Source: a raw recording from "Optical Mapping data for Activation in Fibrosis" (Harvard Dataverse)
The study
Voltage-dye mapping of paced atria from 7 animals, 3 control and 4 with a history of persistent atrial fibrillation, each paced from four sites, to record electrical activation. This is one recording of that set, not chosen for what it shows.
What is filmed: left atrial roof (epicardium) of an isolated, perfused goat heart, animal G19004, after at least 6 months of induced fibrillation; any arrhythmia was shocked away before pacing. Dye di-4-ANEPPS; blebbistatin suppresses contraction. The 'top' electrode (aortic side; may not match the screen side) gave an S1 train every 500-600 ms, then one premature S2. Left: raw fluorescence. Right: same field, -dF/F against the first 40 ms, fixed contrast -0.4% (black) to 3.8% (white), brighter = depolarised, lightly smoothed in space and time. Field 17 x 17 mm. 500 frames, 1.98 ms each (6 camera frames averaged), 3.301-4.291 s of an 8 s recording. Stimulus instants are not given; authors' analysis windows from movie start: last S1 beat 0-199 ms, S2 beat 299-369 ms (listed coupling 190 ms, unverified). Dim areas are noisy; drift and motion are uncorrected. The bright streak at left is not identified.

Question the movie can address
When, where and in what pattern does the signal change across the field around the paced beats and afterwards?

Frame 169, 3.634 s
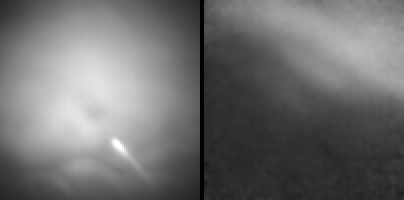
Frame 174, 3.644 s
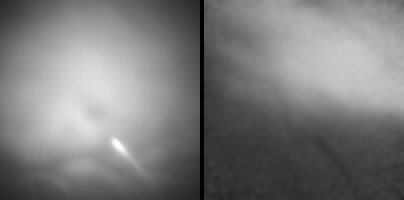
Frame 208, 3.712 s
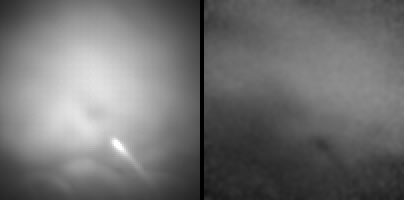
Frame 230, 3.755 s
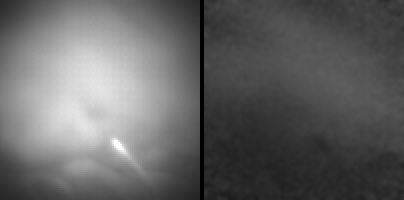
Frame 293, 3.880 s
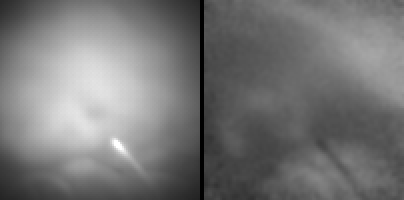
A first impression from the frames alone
Two neighbouring territories respond on opposite beats. Seen: the far region stays near baseline on S2 and the fourth wave, but parts of it rise on the third and fifth. The band inside the entry edge does the reverse, strong on S2 and the fourth and weak on the third and fifth. Established: tissue with long refractoriness can follow only every second beat. Inference: two out-of-phase near-2:1 responses at about 210 ms would create a moving mosaic of block in one small field, a substrate for re-entry. Only two pairs of beats are seen, and the last is unfinished.

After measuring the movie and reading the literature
Two neighbouring atrial patches answer opposite beats
In one recording of one goat atrium with a history of fibrillation, after an early paced beat the muscle nearest the incoming wave responded strongly on the second and fourth waves while the muscle just beyond it responded strongly on the third, with a partial repeat on the fifth before the film ends.

What cannot be tested comes first: there are no later beats, graded pacing, depth signals, stimulus markers or view outside the field. The excerpt holds one complete triple of post-S1 beats and 63 ms of a fifth beat. The cause of the alternation is therefore untested.

The pattern itself is there. In 1 of 1 complete triple, a band inside the entry edge responds strongly, weakly, strongly (0.64, 0.29, 0.64 of its S1 amplitude) while the region beyond the S2 stop line does the reverse (0.22, 0.65, 0.16), and upstroke speed alternates likewise. The two classes cover about 40% and 31% of the field. The class medians are selected on the effect; the unselected maps agree, beat 2 correlating 0.92 with beat 4 and -0.54 with beat 3. The start of beat 5 resembles beat 3 (r = 0.83), though its far response is so far seen mainly at bottom right.

Processing did not make it: the raw panel gives the same amplitudes, each 2 ms frame averages only 6 camera frames, and smoothing is small. Projection of depth and sideways spread can blur the boundary, and probably does. Amplitude changes over 2 mm or more and beat 2 and 3 profiles mirror each other. Excerpting matters most: two zones 'following every second beat' rests on one alternation.

My reading is that S2 crosses the band and stops, leaving the far side rested; the next wave finds the band refractory and reaches the far side otherwise; then roles swap. Full responses are 440 and 463 ms apart. A large difference in refractoriness is not required, as the S2 intervals at which the band succeeds and the far side fails are nearly equal.

Several measurements go against a tidy version. Up-screen travel on beats 3 and 5 holds only in the right half of the far region; the whole region has no net direction. A mid-field patch rises almost with the bottom right. S1 gives no firm early bottom site. The entry strip follows every wave, with mild alternation, and 6% of the field at the border exceeds the cut on all three beats. Intervals were 222, 218 and 188 ms, not a steady 210. Re-entry was not seen within the field, so a 'substrate for re-entry' is speculation.

No other animal shows it: 0 of 3 informative triples in G19003, which has only small patches, and 0 of 1 in G19009; three movies cannot test it. This is one animal, so no statement about AF against control follows.

The inferred source paper analyses S1 and S2 only. The nearest result opened, PMC4357036, ties optical amplitude alternans to 2:1 block in ischaemic ventricle. What remains new is an atrial example after one premature beat.

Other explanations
1. Large intrinsic refractoriness difference, each territory 2:1 on its own (about 15% as main cause). For: S2 at about 235 ms fails in the far region and passes the band. Against: those intervals are nearly equal and the band then fails at about 215 ms. Not tested by steady pacing.
2. Far responses on beats 3 and 5 are an independent or re-entrant wave (about 30%, overlapping). For: up-screen travel in the right half; beats 3-5 are unprogrammed. Against: equal 39 ms delays, two events only.
3. Discordant amplitude or duration alternans with propagation everywhere (about 15%). For: gradual amplitude gradients, and the entry strip itself alternates mildly (0.70, 0.56, 0.63). Against: far amplitude 0.16-0.22 with slow upstrokes on beats 2 and 4, and band slope 0.16 on beat 3.
4. Summing of depth layers, or sideways light scatter and electrotonic spread (about 25% that 'block' is only superficial). Mixing probably explains much of the border zone and the small residual signals, since beat 2 and 3 profiles mirror each other. It cannot create the alternation itself.
5. Drift, motion, display or noise (<3%): raw and processed panels agree.
Shares overlap.

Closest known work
Nearest: PMC4357036 (opened, passages): ischaemic rabbit ventricle, optical amplitude alternans coinciding with intramural 2:1 block on microelectrodes, discordant upstroke alternans, and models of electrotonic alternans around a 2:1 area. Same: optical amplitude alternation tied to 2:1 block with neighbouring zones of opposite sign. Differs: ventricle, ischaemia, steady pacing. Left as new: in an atrium after one S2, two adjoining zones each low on the other's strong beat, in one triple of one animal.
PMC8496790 (opened): same preparation, S2-induced direction-dependent block lines; no later beats.
PMC6516663 (opened, passages): rabbit ventricle, spatial alternans and unidirectional block before fibrillation.
PMC7047215 (opened, passages): atrial model and human mapping, layer dissociation and breakthroughs; bears on a deep second route.
PMC3877395, PMC5655020, PMC3390356 (abstracts only): out-of-phase duration or calcium alternans. PMC11604714 (abstract only): functional unidirectional block starting flutter.

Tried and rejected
My earlier claim that the far wave simply starts at the opposite edge is narrowed: plane fits support up-screen travel only in the right half of the far region.
The claim that a bottom-right site is early already on S1 is dropped as support: half-rise is only about 4 ms earlier there, three other far or mid sites cross at the same 93 ms and bottom left earlier (89 ms), and right-half direction on S1 is not different from zero (0.89 [-0.3, 1.8]).
Mixture fits of mid-field traces needed weights of 4-11 on beats 2 and 4, so they do not settle the border zone. Automatic first-site detection gave a false corner hit on beat 3 and was dropped. Timing in weak pixels is unreliable (low R2, 0.00-0.37, in far-region fits). Ten searches found no atrial report of adjoining opposite-phase 2:1 territories; only open titles and abstracts are covered.

